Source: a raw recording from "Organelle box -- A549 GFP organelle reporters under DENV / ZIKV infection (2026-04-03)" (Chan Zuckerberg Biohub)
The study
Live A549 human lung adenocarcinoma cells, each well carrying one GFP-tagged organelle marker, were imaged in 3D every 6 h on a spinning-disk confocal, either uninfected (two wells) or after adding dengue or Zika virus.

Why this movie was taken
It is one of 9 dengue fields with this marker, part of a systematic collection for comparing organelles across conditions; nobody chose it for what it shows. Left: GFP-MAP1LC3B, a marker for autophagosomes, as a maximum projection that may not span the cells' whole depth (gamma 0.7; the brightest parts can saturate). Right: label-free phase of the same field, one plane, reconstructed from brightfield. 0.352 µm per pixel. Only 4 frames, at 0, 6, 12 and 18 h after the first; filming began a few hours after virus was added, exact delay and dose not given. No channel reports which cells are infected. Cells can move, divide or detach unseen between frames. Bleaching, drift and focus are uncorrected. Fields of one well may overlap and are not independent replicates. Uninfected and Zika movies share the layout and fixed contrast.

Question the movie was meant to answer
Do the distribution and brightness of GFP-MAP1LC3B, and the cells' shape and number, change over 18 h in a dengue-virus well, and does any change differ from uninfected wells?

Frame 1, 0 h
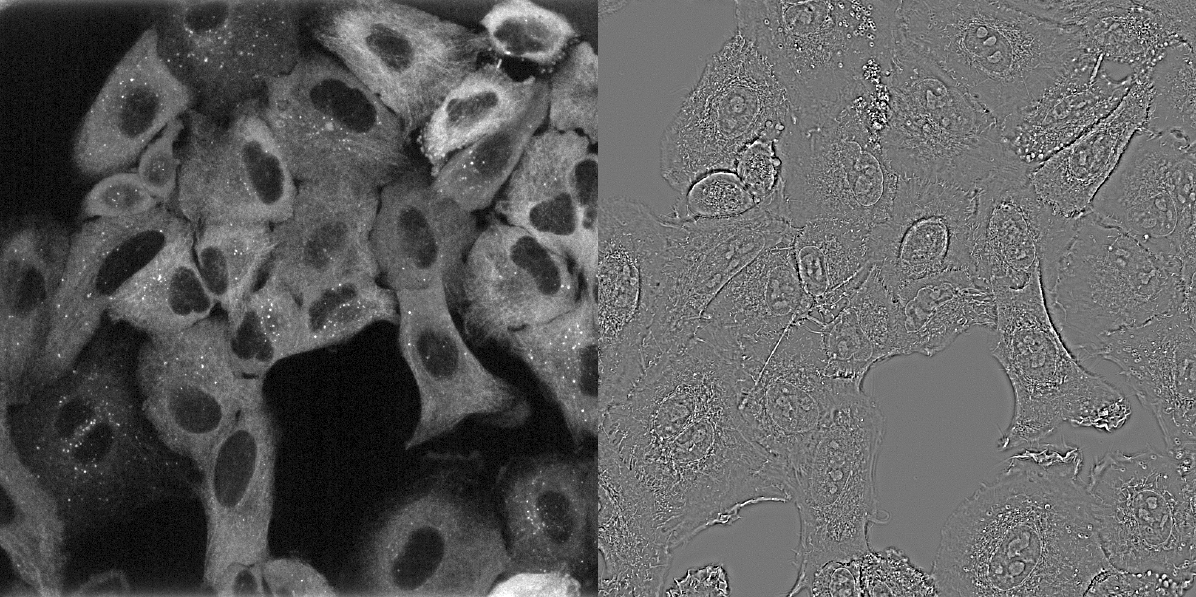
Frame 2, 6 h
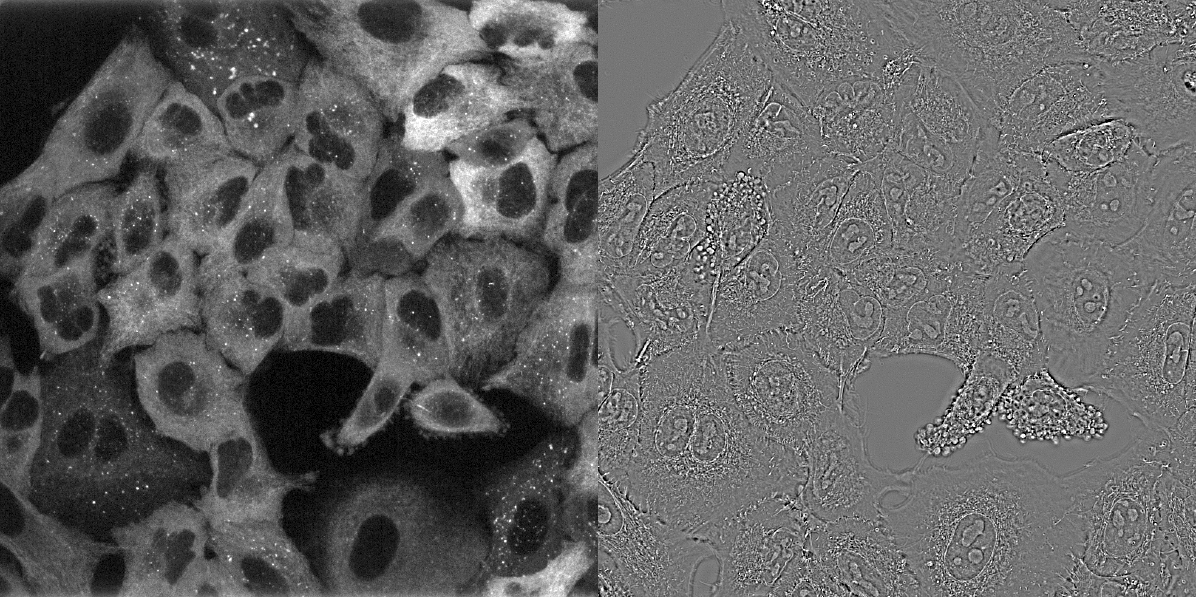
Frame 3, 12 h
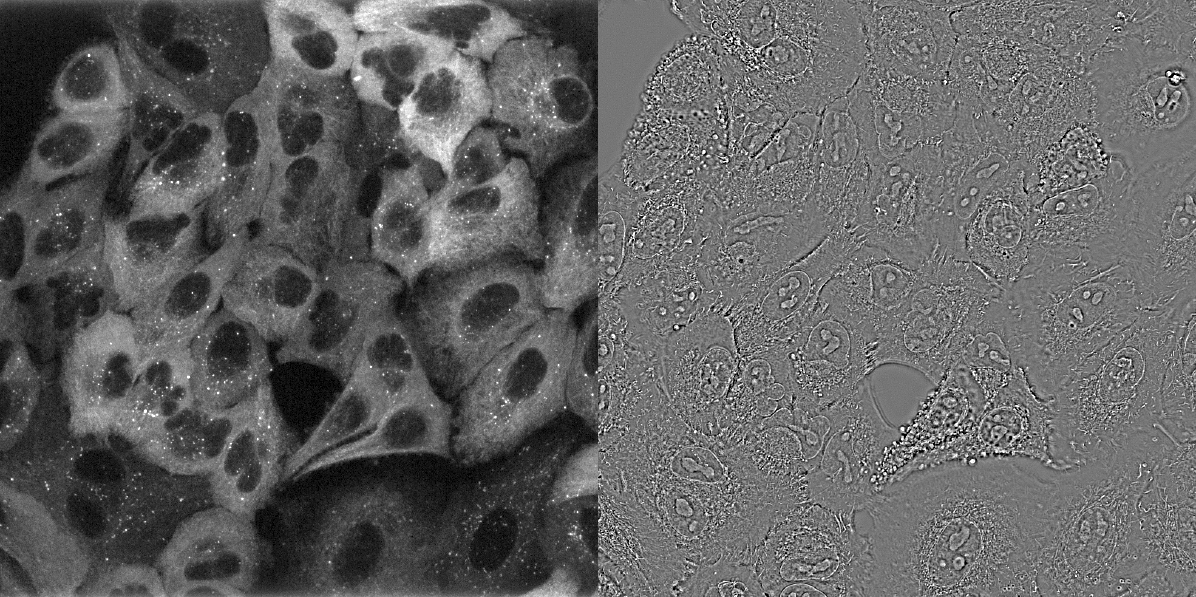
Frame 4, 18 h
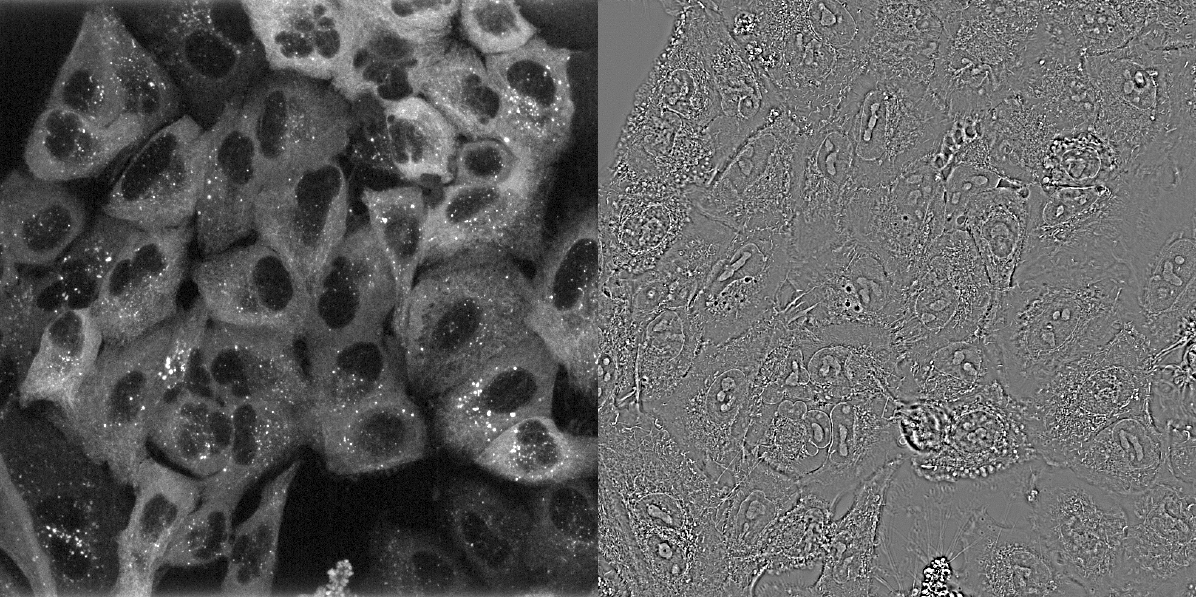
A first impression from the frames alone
LC3B puncta rise late while the diffuse LC3B pool persists. At 18 h, bright LC3B puncta are more numerous and larger in many cells, while the cytoplasm keeps its diffuse LC3B. The notes give about 4 to 7 bright puncta per 1000 µm² from 12 to 18 h, with no comparable rise in four uninfected fields that became as crowded. Net accumulation of autophagosomes or LC3B-positive autolysosomes is the simplest reading, and it appears earlier than the 36-48 h degradation block reported in other dengue-infected A549 work. Faster formation, slower clearance, stress from medium or handling, and well-to-well variation all remain possible.

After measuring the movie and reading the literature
Bright autophagy dots increase late in dengue-exposed cells
Over 18 hours of filming, bright dots of the autophagy protein LC3B became about 1.4 to 2.2 times denser in three of three fields from one dengue-exposed well but in none of four uninfected fields, which fits what is already published on dengue and autophagy.

LC3B gathers into dots when it attaches to vesicle membranes. The finding says these dots multiply late in a dengue well while diffuse LC3B remains.

What cannot be tested comes first. Nothing marks infected cells, there is one dengue well and one Zika well, and no drug or second reporter separates faster formation from slower clearance. Virus as cause is therefore inference.

The dots do increase. Bright puncta in the main field were 2.5, 3.4, 3.7 and 6.8 per 1000 µm² of cell at 0, 6, 12 and 18 h, with perinuclear clusters plain to see. Diffuse signal dims 13%, within the uninfected range of 5-14%, so its persistence is not distinctive.

Focus could have produced part of this. Spots look sharper at 18 h, and the maximum projection may not span the cell. I blurred the sharper frame of each pair until spot profiles matched. The 18 h/0 h ratios then became 2.16, 1.86 and 1.39 in three of three dengue fields, 0.64, 0.83, 0.79 and 0.82 in four uninfected fields, and 1.78 and 1.62 in two Zika fields. One uninfected field sharpened as much without rising. The change thus survives but shrinks to about 1.4-2.2 fold. A true depth check needs the raw stacks.

Other measurements narrow the claim. The rise belongs to bright puncta; the faintest class hardly changes in two dengue fields. One uninfected field began at 5.8, close to the dengue endpoint of 6.0-7.2. Another rose threefold in the brightest coarse class, on only 2 to 9 objects. Zika_0 shows no rise at the highest fine threshold. Timing also varies: DENV_4 had risen by 12 h.

Crowding is unlikely to explain it: uninfected fields filled in without a rise, and DENV_4 rose at constant cover. A non-infectious effect of the inoculum or well remains open at 25%. Flavivirus-associated net accumulation of LC3B vesicles is the best explanation at about 60%.

The record has no paper, but the biology is published. The nearest paper opened reports more LC3 puncta and rising LC3-II in dengue-infected A549 cells. LC3 lipidation from 12 h, and GFP-LC3 puncta at 24 h in HeLa, are also reported, as is LC3-II at 18-24 h of Zika in HUVEC. "Earlier than the known block" is not supported: accumulation and block are different readouts, filming began hours after virus, and that block was not found in my searches. What remains new is live six-hourly sampling in one well.

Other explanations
1. Well, inoculum or medium effect without infection: about 25%. For: one well per virus; dengue fields start denser (0.70-0.77 cover against 0.48-0.63 uninfected). Against: uninfected fields reaching 0.75-0.83 do not rise; DENV_4 rises at constant cover; Zika rises in sparse fields (0.54 and 0.73 at 18 h). Mock-inoculated and heat-inactivated controls are absent.
2. Focus or projection depth as the main cause: about 10%; as a partial contributor, likely. For: sharper spots at 18 h in all dengue and Zika fields; matching cuts DENV_3 to 1.39. Against: uninfected2_5 sharpens as much (0.63 to 0.56) without a rise (matched 0.79); all three dengue fields still rise after matching; nuclear-edge sharpness in main is equal at 6 h and 18 h (0.100), and in DENV_4 falls (0.090 to 0.086). Uniform blur is only a stand-in for a change in depth.
3. Cell turnover or migration of puncta-rich cells: about 5%. Against: rise spread over tiles in main. Cells were not tracked.
4. Faster formation versus slower clearance: cannot be separated; both are inside the explanation above.

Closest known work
Nearest: PMC8540618 (opened). DENV2 in A549: more LC3 puncta by confocal at 36 h, LC3-II rising with viral proteins on blots sampled at 12, 24, 36 and 48 h; chloroquine raised LC3-II further, which argues against a complete clearance block. Same cells and marker protein; differs in fixed, antibody-stained cells, MOI 10 and later puncta time.
PMC4823927 (opened): dengue-2; LC3 lipidation rises from 12 to 36 h; GFP-LC3 puncta counted in HeLa at 24 h. Nearest in timing and readout; other cells.
PMC5765116 (opened): A549 and Huh7, DENV2; ER stress from 12 h, LC3-II up at 36 and 48 h. Blots in A549.
PMC5977252 (opened): Zika in HUVEC; LC3-II up at 18-24 h, LC3 dots at 24 h, p62 falling.
PMC3848819 (not opened; abstract): dengue-induced autophagy in mice, already reported in cell lines.
The first reader's 36-48 h degradation block in dengue-infected A549 was not found (searches 20, 26, 37).
Left as new: only live 6-hourly sampling in one dengue well.

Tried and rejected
A low coarse threshold (s = 2, DoG > 90) gave 6.0 to 8.6 in main and no rise in DENV_3 (6.3 to 6.2). Faint thresholds (40, 70) barely rise in main (62 to 66; 29 to 37) and DENV_3 (56 to 59; 26 to 30); these include cytoplasmic texture. The faint-class result is kept as a limit on the claim. Over-blurring 18 h by 0.7 px reduces the fine count to 3.9, 4.0 and 3.6 against 2.5, 3.2 and 3.2 at 0 h. Puncta over nuclei was uninformative because the dark-nucleus mask excludes bright spots. Field-overlap correlation was inconclusive; uninfected2_5 and uninfected2_2 may share a strip (r 0.71). Phase crops showed granular cytoplasm at clusters without one-to-one matching. Checks failed; a check printed nothing and was rerun as a check.

